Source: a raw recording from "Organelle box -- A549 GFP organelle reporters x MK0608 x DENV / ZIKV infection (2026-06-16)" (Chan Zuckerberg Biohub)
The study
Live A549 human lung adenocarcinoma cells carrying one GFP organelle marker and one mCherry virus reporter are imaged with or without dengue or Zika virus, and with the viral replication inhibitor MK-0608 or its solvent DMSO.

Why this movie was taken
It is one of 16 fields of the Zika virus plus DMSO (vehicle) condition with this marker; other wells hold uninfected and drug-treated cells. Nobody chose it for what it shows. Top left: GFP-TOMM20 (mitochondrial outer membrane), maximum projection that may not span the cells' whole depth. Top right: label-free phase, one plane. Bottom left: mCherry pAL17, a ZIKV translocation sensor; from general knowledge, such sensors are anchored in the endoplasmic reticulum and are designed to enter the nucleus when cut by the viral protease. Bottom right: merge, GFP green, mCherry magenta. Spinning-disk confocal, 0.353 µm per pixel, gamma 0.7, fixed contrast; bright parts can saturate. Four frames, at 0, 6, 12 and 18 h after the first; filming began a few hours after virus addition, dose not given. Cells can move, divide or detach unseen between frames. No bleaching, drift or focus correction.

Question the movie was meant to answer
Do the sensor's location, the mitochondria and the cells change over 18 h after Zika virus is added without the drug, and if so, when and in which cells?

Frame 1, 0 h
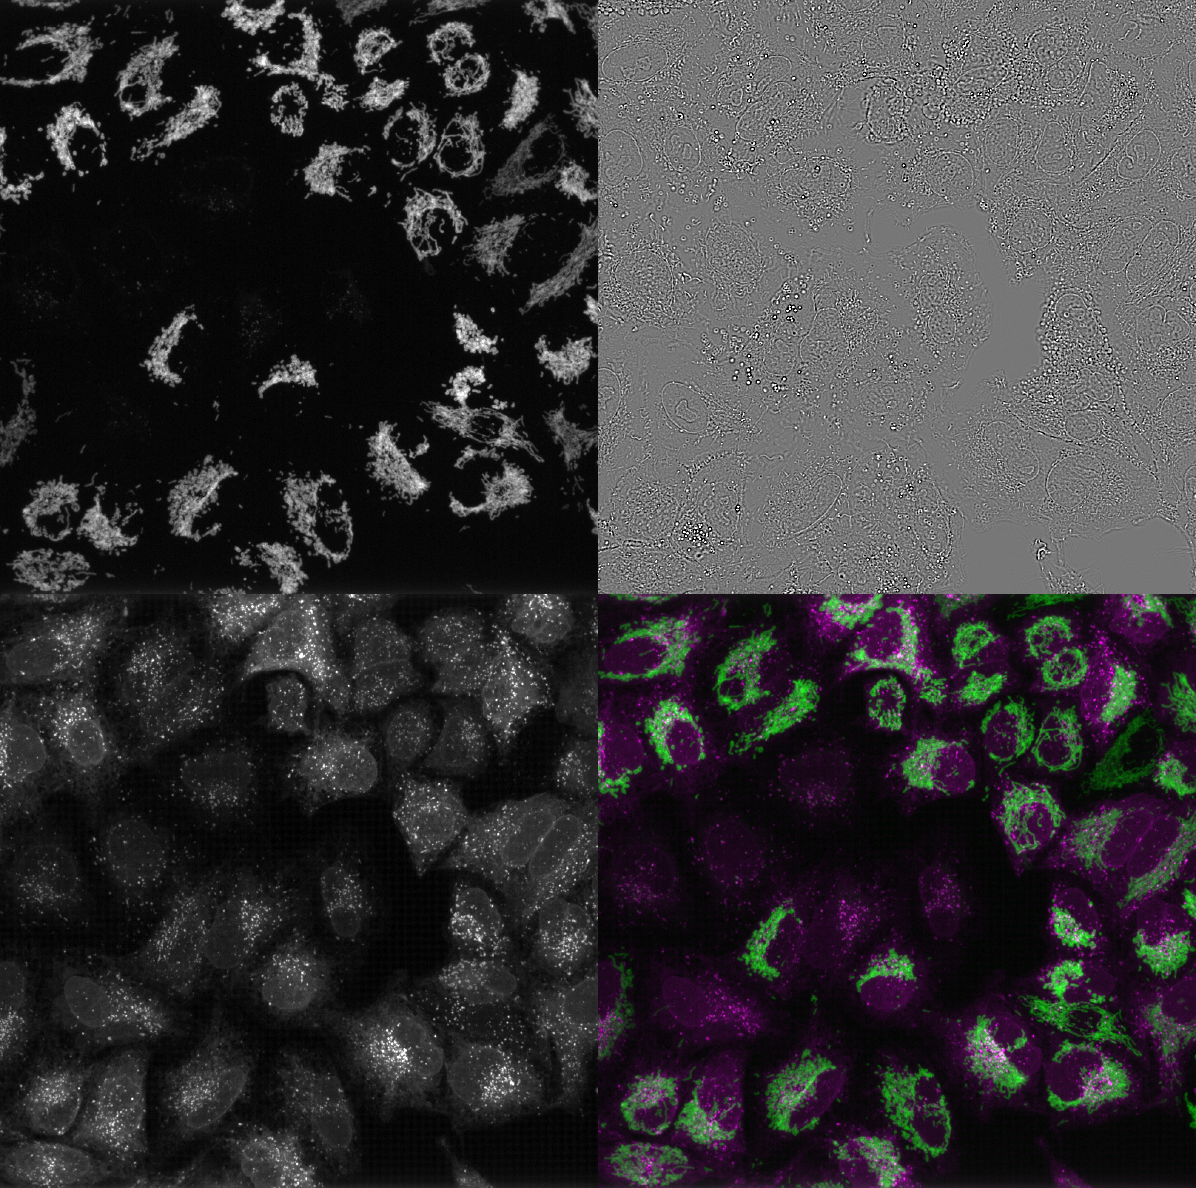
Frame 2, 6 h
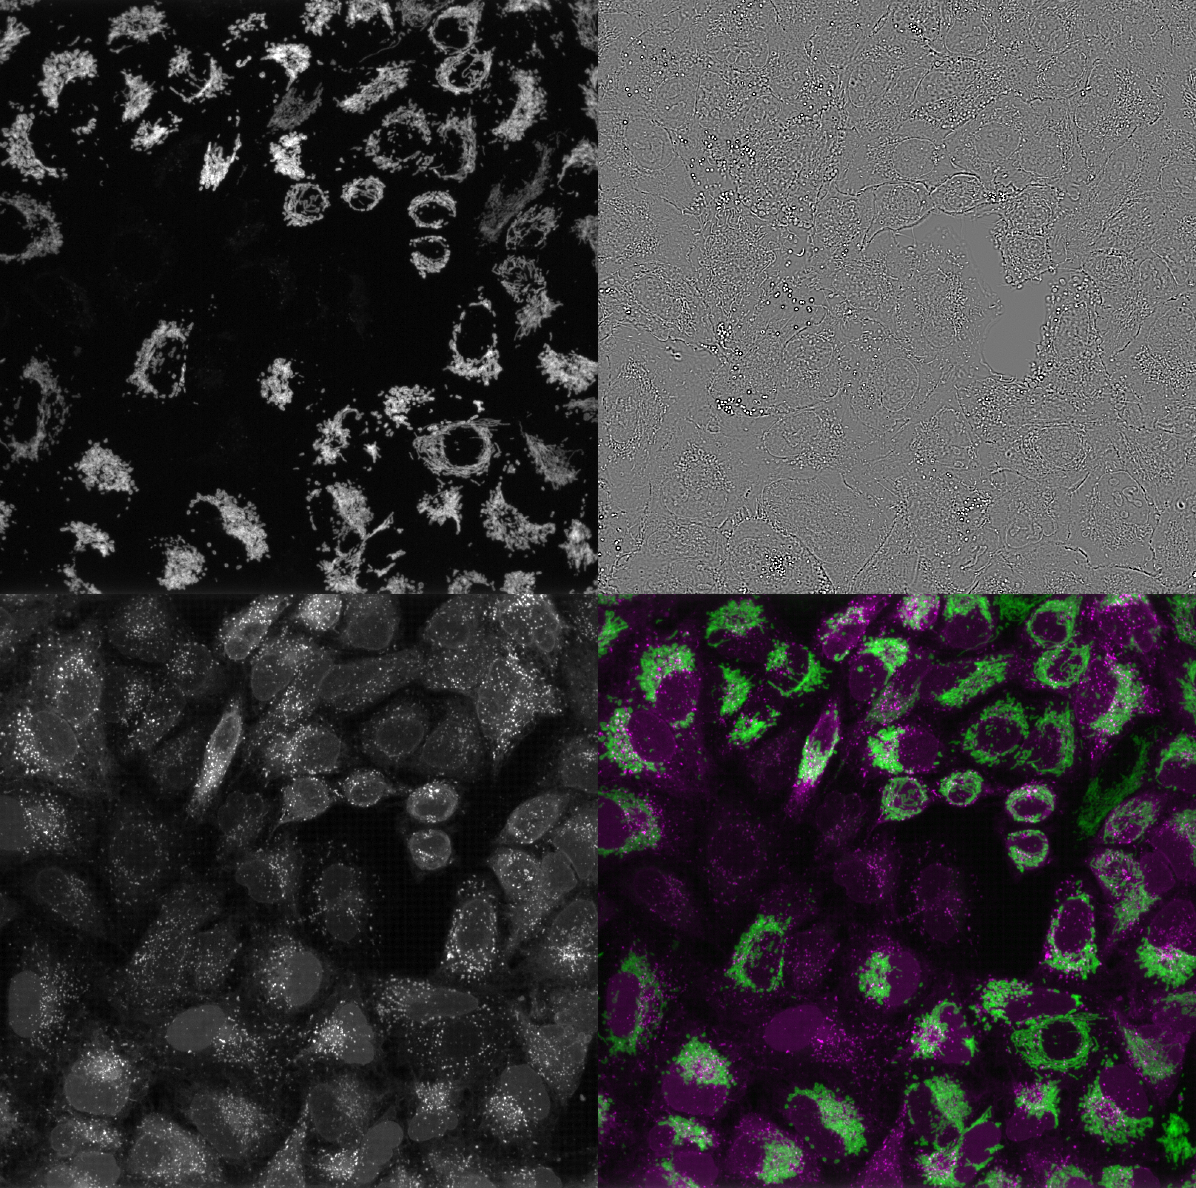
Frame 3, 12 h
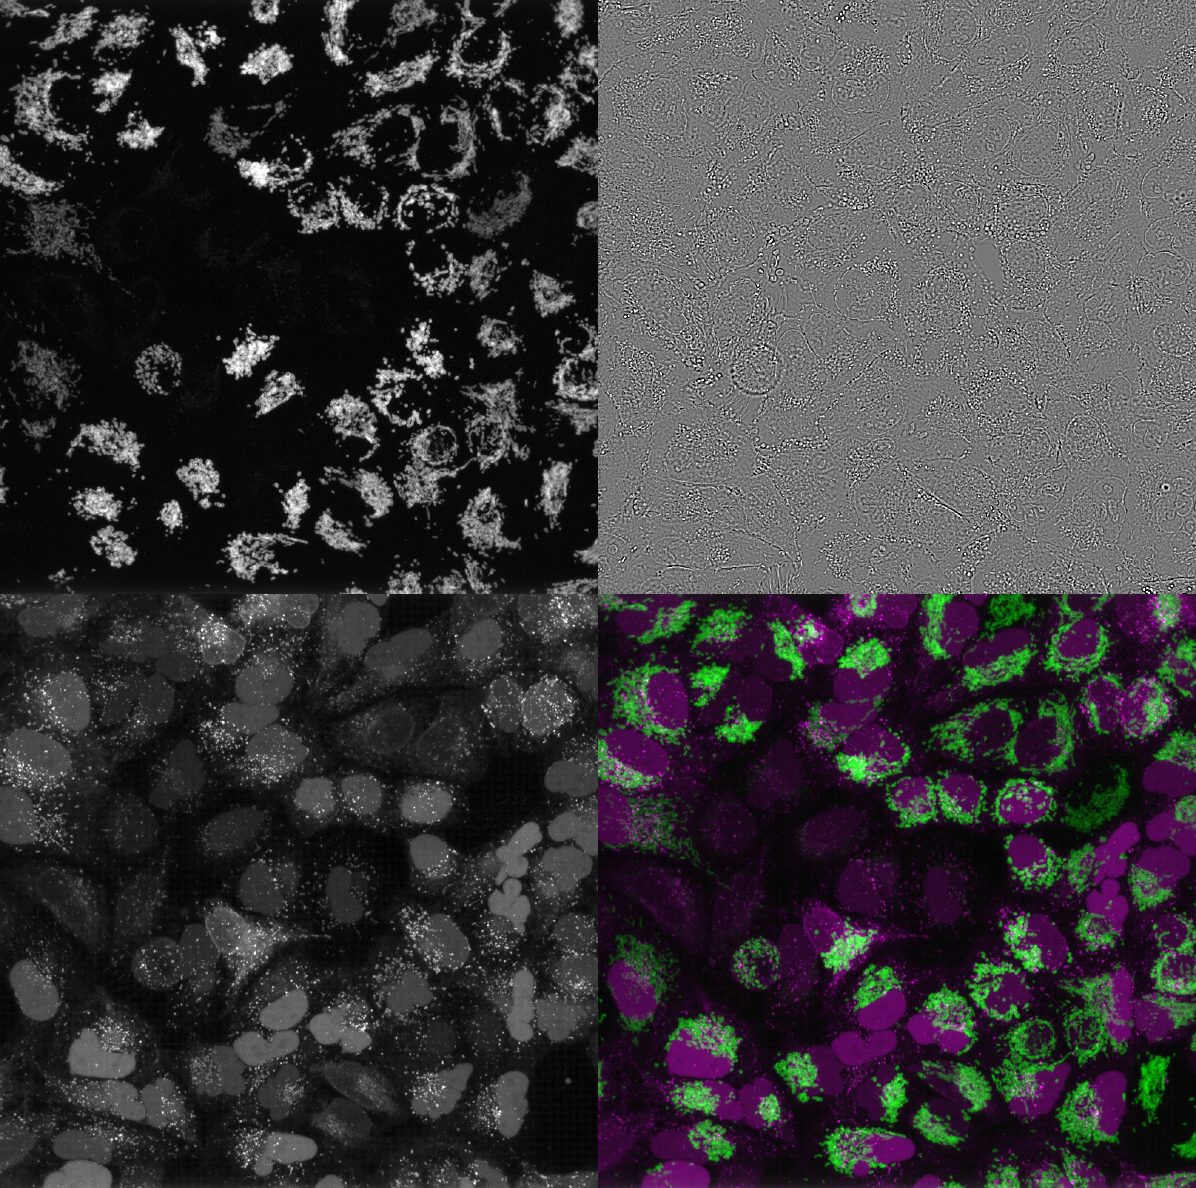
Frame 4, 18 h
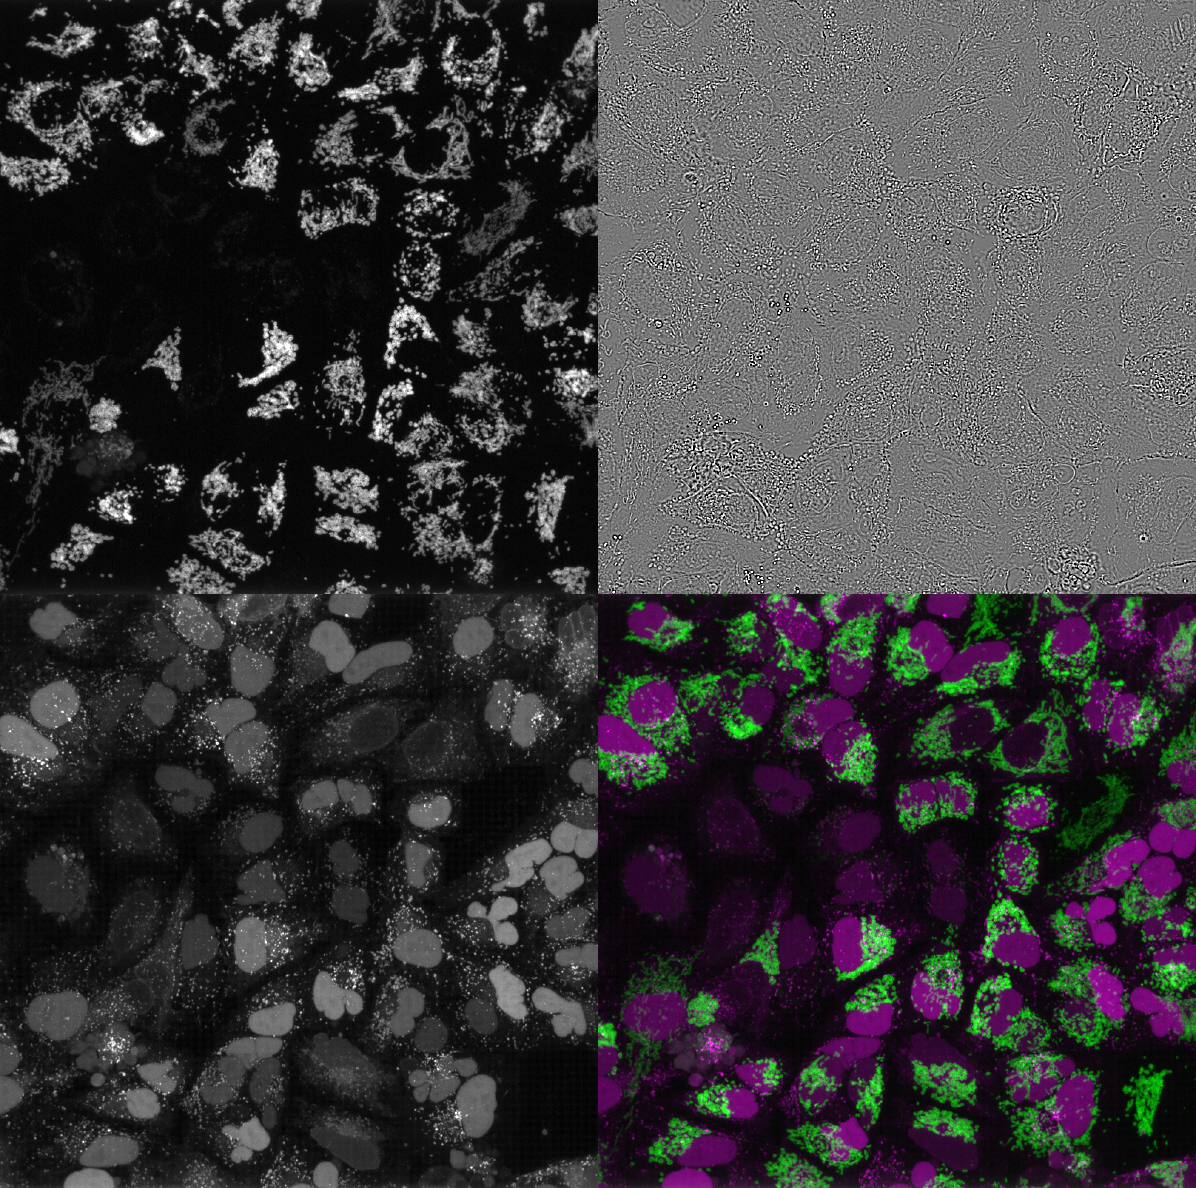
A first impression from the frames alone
Lobing and near-segmentation of nuclei become more severe as cleaved sensor accumulates. Seen: the brightest pAL17 nuclei at 12 h are often kidney-shaped. By 18 h some look nearly segmented, and some probable daughter nuclei that were rounded at 12 h are notched. Known: flaviviruses reorganise microtubules and intermediate filaments around perinuclear replication sites. Inference: a growing replication compartment, or the compact mitochondrial and cytoskeletal mass beside the nucleus, may indent the envelope. Alternatives are lamina weakening, crowding, failed division, or several overlapping nuclei in projection. Deeply folded nuclei with little sensor at the upper right show that a visible shift is not required.

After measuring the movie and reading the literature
Lobed nuclei in Zika-infected cells: real, mostly known
In one Zika-infected field of lung cells about half of the outlined nuclei are notched or lobed (22 of 44 at 18 h) and one is nearly split into three, but they did not become more lobed over the last 6 h, lobed nuclei also occur in uninfected and drug-treated cells, and bean-shaped nuclei beside the Zika viral factory are already published.

Three tests limit this finding. Worsening over time was tested and not found. A link to sensor level was weak and inconsistent. An uninfected comparison with the same measure could not be run, because uninfected nuclei are not filled with sensor.

What is seen is real. Cleaved sensor fills most nuclei by 12 h, and many are kidney-shaped or lobed. The strongest cases lie in the crowded right-edge group. Two nuclei there look oval at 0 h, creased at 6 h and lobed at 12 h, with identity inferred across the gaps. One of 44 measured nuclei at 18 h is a trilobe with thin bridges.

Across the field, 16 of 32 nuclei at 12 h and 22 of 44 at 18 h were below 0.92 solidity, with equal medians. Of 14 matched nuclei nine became less solid and five did not (median change -0.007). In the second infected field only two of nine became less solid. Of four round probable daughters two became clearly notched. Brightness correlated with lobing in the main field at 12 h (rho -0.40, p=0.02), but not at 18 h nor in the second field. Drug-treated fields gave no consistent sign.

Lobing is not special to productive infection. Lobed or folded nuclei occur in both uninfected and both drug-treated fields opened, including cells with little nuclear sensor. They look fewer and milder, but this was judged by eye, unblinded, and there only the envelope rim shows the outline. Brightness-matched nuclei did not differ with drug (14 of 37 and 5 of 16 below 0.92), though the drug masks are few and poor. One drug field had 1 of 14 below 0.92 and the other 7 of 12.

The cause is untested. Several right-edge concavities face a rounded, faint zone ringed by mitochondria, which fits the Zika replication compartment. PMC8699624 reports concave bean-shaped nuclei beside that compartment, and PMC13288479 describes one-sided replication vesicles in infected A549 cells. That this is the same compartment, and that it pushes on the nucleus, is inference. Overlap in projection cannot be excluded for individual nuclei.

A side result: projected area fell in 22 of 23 matched nuclei over both infected fields, but masks may contribute and there is no control.

Verdict: real lobed nuclei, no supported worsening with sensor, a common A549 baseline, and a published precedent. Only the near-segmented extreme, one nucleus in 44, was not found in what I read. Z-stacks with a DNA or lamin label in density-matched wells would settle it.

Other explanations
1. Wholly baseline lobing, merely revealed by sensor filling: 25%. For: 4 of 4 control fields have lobed nuclei, and brightness-matched C5 and D5 nuclei do not differ (grey 70-110: medians 0.938, n=37, and 0.939, n=16, p=0.78; grey 55-110: 17/44 and 7/22 below 0.92, p=0.79). Against: two right-edge nuclei seem to go from oval to lobed, D5_5 alone has 1/14, and D5_15 masks are poor.
2. Lamina weakening or shrinkage before death, with the envelope folding: 10%. For: projected area fell in 22 of 23 matched nuclei. Against: no lamin marker, no control, and solidity did not fall on average.
3. Overlapping nuclei or failed division: 5% for the main examples. For: some touching pairs are two nuclei. Against: continuous bridges and equal brightness across the trilobe. Needs z-stacks.
4. Crowding: may contribute to any of these; the strongest cases and the uninfected lobed nuclei are both in clusters. Not tested.

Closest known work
NEAREST: PMC8699624 (opened, passages read): ZIKV in SNB19 astrocytoma cells. Same: a large viroplasm beside the nucleus by 24 h and the nucleus 'typically distorted into a concave bean-like shape adjacent to the viroplasm'. Differs: cell line, and no multi-lobing or sensor comparison in the passages read. Left as new: only the near-segmented extreme, 1 of 44 nuclei.
PMC13288479 (opened, passages read): WNV and ZIKV in A549; replication vesicles gather on one side of the nucleus at the MTOC in vimentin and microtubule cages. No nuclear lobing in the passages returned.
PMC13517270 (opened, passages read): NS3 alone forms a compartment at the nuclear periphery; no nuclear deformation in the passages read.
PMC10754076 (opened, passages read): live imaging of ER gathering into perinuclear main replication compartments; no nuclear shape in the passages read.
PMC10766649 (not opened, abstract): SUN2 links cytoskeleton and nucleoskeleton in flavivirus replication.
PMC4350100 (not opened, abstract): microtubule mislocalisation gives nuclear lobulation, no virus.

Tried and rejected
Local-threshold and multi-threshold segmentation captured puncta clusters or merged cells and are not used as evidence; a check also gave no solidity-brightness correlation. Hand-seeded intensity-window masks plus closing replaced them. Closing fills narrow clefts, so it understates fine lobing, while puncta lying over nuclei bite into masks and overstate it. Exclusions were made after seeing the overlays. The D5 versus C5 test cannot show equivalence. The falling projected area has no control.
Could the image processing have produced it? Only GFP is stated to be a maximum projection; the sensor's projection is not stated. If projected, overlapping nuclei could mimic lobes, and stacked lobes could hide clefts. Size reduction and gamma do not create deep notches, but move threshold contours. Four frames 6 h apart leave identity inferred.

